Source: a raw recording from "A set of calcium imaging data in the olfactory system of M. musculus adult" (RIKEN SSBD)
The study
The authors use in vivo two-photon GCaMP imaging in adult mice at several levels of the olfactory system (sensory neuron cell bodies, their axon terminals in glomeruli, mitral/tufted cells) to compare activity during nasal airflow and during odors at several dilutions.

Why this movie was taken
It is one trial of a concentration series with guaiacol, acetophenone and blank trials; this one is guaiacol 1:2700 (inferred from the file label). The mouse is tracheotomized, with artificial sniffing, one cycle per 0.6 s (inferred). GCaMP3 (brighter when calcium rises) is in mitral/tufted cells, inferred to be dendrites in glomeruli. Both panels show the same 477 x 24 µm strip, 0.66 µm per pixel. Top: gray fluorescence, fixed contrast, lightly smoothed. Bottom: dF/F against the mean of 48-53 s, 4 µm blur: black no change, red +30%, yellow +80%, white +150% or more, blue -25%, cyan -50%. There are 211 frames, 0.104 s apart, each the mean of 3 scans, from 48.0 to 69.9 s of a 73 s recording. Stimulus times are not recorded; odor onset at about 55 s is inferred from other trials, and offset is unknown. Motion and bleaching are uncorrected, so shifts in tissue or focus can also give red or blue.

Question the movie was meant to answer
Does mitral/tufted calcium change around the presentation of this odor dilution and, if so, where, when and in which direction?

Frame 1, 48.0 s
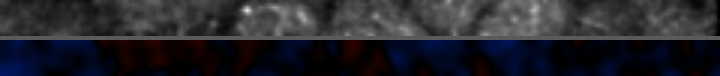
The mitral and tufted cells of the olfactory bulb are resting in their pre-odor state, under artificial sniffing alone. Each sends an apical dendrite into a single glomerulus, where its tuft receives glutamate from sensory axons that share one odorant receptor. Periglomerular and short-axon cells there add inhibition within and between glomeruli, so an odor can either excite or suppress these output neurons. Depolarization and spiking admit calcium, which brightens GCaMP3. In other studies, airflow alone drives some glomeruli, probably through mechanosensitive sensory neurons, so the baseline need not be silent. The trial asks whether dilute guaiacol raises or lowers calcium on top of this drive.

The strip cuts through several rounded, textured domains tens of micrometers wide with darker gaps between them, which fits neighboring glomeruli filled with dendritic tufts. One has a bright rim around a dimmer core, perhaps uneven tuft packing or labeling. Resting brightness mixes indicator level with calcium, so it does not rank activity. Relative to the baseline mean, the tissue shows only faint, patchy rises and dips, and no glomerulus stands out as activated or suppressed. These deviations could be sniff-locked or spontaneous calcium, noise or slight motion; one frame cannot separate them.

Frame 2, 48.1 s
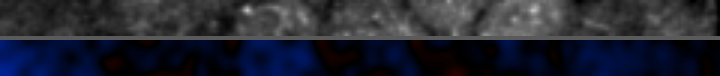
The mitral and tufted dendrites remain in their pre-odor state, with no glomerulus switching on or off. GCaMP3 signal slips about 5% below the baseline mean in the bright-rimmed glomerulus and about 7% below it at the dim end of the strip, and the faint rise seen a moment ago in the tissue between them has mostly faded. The brightest glomerulus barely changes.

A lull between bouts of airflow-driven input is a plausible cause, since 0.1 s is about a sixth of a sniff cycle. A trial without odor at this site shows swings of the same size in the same glomeruli, so dips like this need no odor. The tissue has not slid sideways measurably, although a slight change in depth cannot be excluded. GCaMP3 is slow but not too slow for this: in beating heart cells it dims with a decay time of about 0.2 s [PMC4630588], so a fall of a few percent in 0.1 s is possible. One such step could still be noise; a sniff-locked rhythm would have to repeat every 0.6 s.

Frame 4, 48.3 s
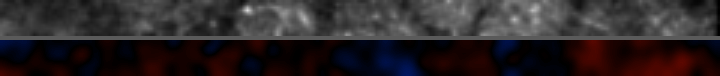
The mitral and tufted dendrites are still in their pre-odor state, but several groups of them may have just received a brief excitatory input together. GCaMP3 signal in the dimmer tissue beyond the brightest glomerulus climbs from near the baseline mean to about 6% above it within 0.1 s. Over the same step the bright-rimmed glomerulus and the dim end of the strip recover from about 5% low to near baseline, while the tissue between the bright-rimmed and brightest glomeruli stays slightly low.

Such a quick rise is feasible for GCaMP3, which brightens faster than it dims, so a bout of airflow-driven glutamate release reaching several glomeruli at once is the simplest explanation. Guaiacol probably can't explain it, as its inferred onset is almost 7 s away. The tissue holds its lateral position, so sideways movement is an unlikely cause, though a small change in depth is not excluded. Airflow would be favored if the rise returns with each 0.6 s sniff.

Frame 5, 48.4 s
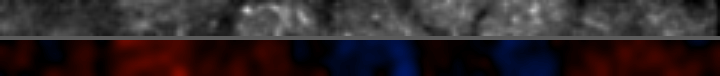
The mitral and tufted dendrites are still in their pre-odor state, and the shared rise is at or near its crest. GCaMP3 signal is now about 6% above the baseline mean in the dim tissue on the far side of the bright-rimmed glomerulus, slightly raised in that glomerulus itself, and still about 5% up beyond the brightest glomerulus. The domain next to the bright-rimmed glomerulus and the brightest glomerulus sit about 4% low, little changed in the first and slightly lower in the second.

Airflow-driven glutamate release probably reaches some glomeruli strongly and others weakly, which would give this mixed pattern without any need for inhibition. Periglomerular and short-axon cells could also be restraining the low domains, but dips this shallow don't show it. The tissue holds its lateral position, so sliding of structures past one another does not explain the contrast between neighbors. A crest about 0.6 s later, near 49.0 s, would fit sniff-locking.

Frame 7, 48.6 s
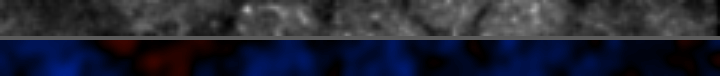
The mitral and tufted dendrites remain in their pre-odor state and now pass together into a trough, with a shallow fall in GCaMP3 signal across most of the strip. The rise beyond the brightest glomerulus lasted roughly 0.3 s and is gone, the bright-rimmed glomerulus is about 6% low again, and the dim end drops from about baseline to 7% below it in 0.1 s. Only a small rise survives beside the bright-rimmed glomerulus, on its dimmer side.

The bright-rimmed glomerulus and the dim end have now gone from dip to crest to dip in about 0.5 to 0.6 s, close to one sniff cycle. A lull in airflow-driven sensory input would lower calcium in many glomeruli together in just this way, and a no-odor trial at the same site shows falls of the same size. This explains the drop better than inhibition, which would not need to be shared or timed to the sniff. Lateral movement is too small to matter; a ventilation-linked change in depth remains possible. One cycle proves little, so the rhythm still has to repeat.

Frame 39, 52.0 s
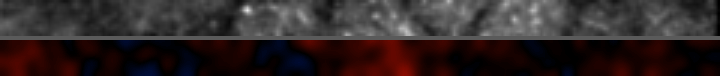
The mitral and tufted dendrites have not yet met guaiacol, but airflow is already driving many of them in rhythm, and one glomerular domain now sits in a higher state than at 48.6 s. Tufts between the bright-rimmed and brightest glomeruli have gone from slightly below the baseline mean to modestly above it, peaking near 16% at 51.4 s, sagging by 51.8 s and climbing again now. The 51.4 s pulse fills the domain and largely stops at its border, as expected if one glomerulus's tufts share a burst of stronger airflow-driven or spontaneous glutamate input.

The dim end, the bright-rimmed glomerulus and the far-end domains have meanwhile swung about 5% either side of their mean every 0.6 s, cresting nearly together. The brightest glomerulus and the raised domain swing about half as much. The swing changes size at glomerular borders, recurs in a no-odor trial at this site, and comes without matching lateral shifts of the tissue. This favors sniff-locked calcium over movement, although a small ventilation-linked change in depth could add to it.

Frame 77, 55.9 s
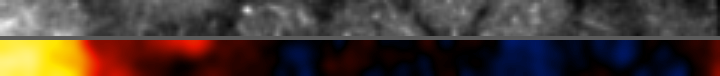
Mitral and tufted dendrites in the glomerulus at the dim end of the strip, beyond the bright-rimmed one, are now strongly excited. Their GCaMP3 signal is near baseline at 55.3 s, climbs within about 0.3 s to roughly 75% above it, sags slightly, then exceeds 90% at 55.9 s. The second climb, about one sniff after the first, suggests that successive sniffs add glutamate faster than calcium and GCaMP3 recover. The timing fits guaiacol arrival, a no-odor trial shows no such rise, and the sharp border fits tufts sharing one receptor's input.

The neighboring tissue builds a weaker rise, perhaps from other glomeruli, lateral dendrites or out-of-focus light. The bright-rimmed glomerulus rises and falls back as it did before. The domain raised at 52.0 s pulsed once more near 53.8 s and is now near baseline, so its rises were temporary.

The brightest glomerulus has been about 5% low since 55.3 s. A weaker guaiacol trial shows a similar dip and the no-odor trial does not, so weak odor-linked suppression is possible. However, the signal was already drifting down before the response, and the shift is only slightly larger than its earlier wandering.

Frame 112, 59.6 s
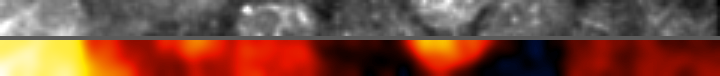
Guaiacol's excitation has spread from one glomerulus to several, each with its own strength and timing. The mitral and tufted tufts at the first responder are higher still, cycling between roughly 90% and 125% above baseline. The cup-shaped glomerulus bordering the brightest one, silent at 55.9 s, joins within the next 0.2 s, about one sniff after the first responder, then builds sniff by sniff to crests of 80 to 90% near 59.3 s. The bright-rimmed glomerulus and far-end domains join in that same sniff, reaching about 50% and 25%. Structures hold position, so calcium explains this better than movement.

The later recruits probably have lower-affinity receptors that need more odor than the first sniff brought, or must first overcome periglomerular inhibition.

The order of crests repeats in every sniff: first responder, far-end domains about 0.1 s later, then the bright-rimmed and cup-shaped glomeruli about 0.2 s after the first. The first responder's crest now comes about 0.1 s earlier than before odor, as stronger drive could produce. Strength alone does not set the order, since the weak far end crests before the stronger cup-shaped glomerulus.

The brightest glomerulus's dip has eased toward baseline, with only a faint sniff swing. Weak suppression remains possible but unproven.

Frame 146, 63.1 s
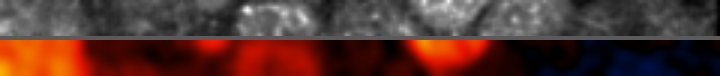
Guaiacol's excitation of the mitral and tufted tufts is receding unevenly, starting near 61.8 s. The first responder has dropped from about 90 to 120% above baseline to roughly 45 to 75%, yet still rises and falls with each sniff. Its weaker neighbor falls to about 10%, and the far-end domains, highest at 61.6 s, are back around baseline. The cup-shaped glomerulus is about 40% up and the bright-rimmed one swings between about 20 and 40%. Structures hold position, so falling calcium is the likeliest cause.

Odor removal is the simplest explanation, because several glomeruli turn down together after about 6 s of response, and they do so at the same moment in a weaker guaiacol trial. Receptor adaptation and periglomerular feedback could add to it. The first responder's pulses remain about twice their pre-odor size, so some odor drive probably continues on top of the airflow rhythm.

The cup-shaped glomerulus has changed its timing. Its crest slid later, from about 0.2 s after the first responder's to nearly half a cycle after it, so it now crests (62.5 s) as the first responder troughs. Its early-phase input may have been lost first, leaving a later one. The brightest glomerulus rises about 5% above baseline as the others fall, perhaps a mild release from suppression.

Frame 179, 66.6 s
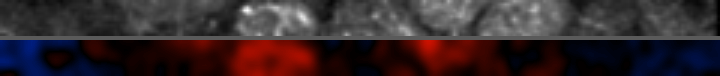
The first responder's mitral and tufted tufts have stopped responding to guaiacol. GCaMP3 there has fallen from roughly 45 to 75% above baseline to near or slightly below it by about 66 s, with only a trace of a sniff pulse left. Airflow evidently continues, as the bright-rimmed glomerulus still swings from about 5% near 66.1 s to 20% near 66.5 s and the far-end domains keep their rhythm. The first responder also pulsed by about 5% either side before odor, so it has lost not just the odor drive but much of its ordinary airflow-driven swing. Sensory adaptation, synaptic depression or after-inhibition could each damp it.

Recovery is uneven. The cup-shaped glomerulus sinks to about 20%, but its sniff pulses continue, cresting near 35 to 40% at 65.5 s and again, mainly on the side toward the bright-rimmed glomerulus, near 30% at 66.2 s. Each crest comes at the bright-rimmed glomerulus's trough. Half a cycle of separation held over the whole decline suggests input at a different sniff phase, perhaps to a subset of tufts or an overlapping glomerulus. The slight undershoot in the first responder fits the same damped state, though a fall this small could still be focus or bleaching.

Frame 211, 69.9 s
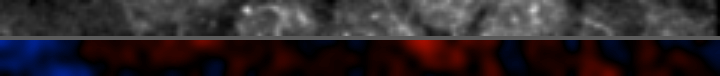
Guaiacol's excitation has nearly drained from the mitral and tufted tufts, leaving the weak airflow rhythm in most of them. The bright-rimmed glomerulus falls from about 20% to swing around baseline, so its earlier raised level was probably odor-dependent while its rhythm was not. The far-end domains swing in similar timing and at their pre-odor size, about 5% either side, as airflow-driven input would.

The cup-shaped glomerulus keeps a weak, irregular pulse on its side toward the bright-rimmed one, reaching 15 to 20% near 69.1 and 69.8 s, still around the bright-rimmed glomerulus's low points. This weakly supports the case for a different sniff phase.

The first responder stays roughly 5 to 10% below baseline throughout the cycle, with a fairly sharp border, and its sniff swing is only about a third of its pre-odor size. A weaker guaiacol trial shows the same dip and loss of rhythm in the same glomerulus, while a no-odor trial shows neither. This makes bleaching or focus drift a poor explanation and favors an after-effect of strong excitation: after-inhibition, cell hyperpolarization or reduced glutamate release from fatigued sensory terminals. Loss of input deserves weight, because suppressed calcium in these tufts usually accompanies suppressed glutamate input in other work [PMC8059884].

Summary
Mitral and tufted tufts pool glutamate from sensory axons sharing one receptor, while local interneurons restrain them; GCaMP3 reports the resulting calcium. From 48 to 55 s, airflow alone drove swings of about 5% every 0.6 s in the dim-end, bright-rimmed and far-end glomeruli and smaller ones elsewhere; one domain also pulsed briefly near 51.4 and 53.8 s. At about 55.4 s the first responder switched on within a few frames, passed 90% by 55.9 s and held a plateau rippling with sniffs, until about 61.8 s. The cup-shaped, bright-rimmed and far-end glomeruli joined one sniff later, near 56.0 s, the cup building to 80 to 90% by 59.3 s. The sustained plateau argues against rapid adaptation. The first responder then declined over about 4 s, reaching baseline near 66 s and settling about 8% below it with most of its airflow rhythm gone. The cup-shaped glomerulus kept a weak pulse that had moved to the opposite sniff phase from the bright-rimmed one. The brightest glomerulus was never excited.

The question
Largely answered. Calcium rises in selected glomeruli: the first responder from about 55.4 s, the cup-shaped, bright-rimmed and far-end ones from about 56.0 s, falling again from about 61.8 s. A no-odor trial at the same site shows none of these rises, so odor caused them. Acetophenone 1:2700 instead strongly excites the brightest glomerulus and hardly affects the first responder, so the pattern depends on the odor. Decreases are smaller. The first responder's late dip recurs with guaiacol 1:8100 and not in the blank, so it is probably real. The brightest glomerulus dips about 5% from 55.3 s and rebounds near 62 s in both guaiacol trials, but the dip barely exceeds its earlier wandering, so suppression there is only likely. Guaiacol three times weaker gives almost the same plateau, so the first responder is probably near saturation. Exact latency and offset cannot be assigned without stimulus times.

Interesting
1. The first responder took about 4 s to fall, far longer than GCaMP3 decay, and fell faster (half-way at 62.4 instead of 63.3 s) at the weaker dose. Odor may linger in the nose or on receptors. Moderately confident; record odor concentration with a photoionization detector and image sensory terminals simultaneously.

2. During odor the cup-shaped glomerulus crested about 0.2 s after the first responder; as the response ended its crest slid roughly 0.25 s later, to the bright-rimmed glomerulus's trough. The same happens at 1:8100. Odor and airflow, or different tuft subsets, may drive it at different sniff phases. Moderately confident; average many sniffs aligned to recorded airflow, and trace tufts in three dimensions.

3. After odor the first responder dips and its airflow swing falls from about 5% to 2%, while other glomeruli keep theirs. This could be after-inhibition, hyperpolarization or fatigued sensory input. The effect is fairly certain, the cause is not; image glutamate with calcium, extend recordings, and block GABA receptors locally.

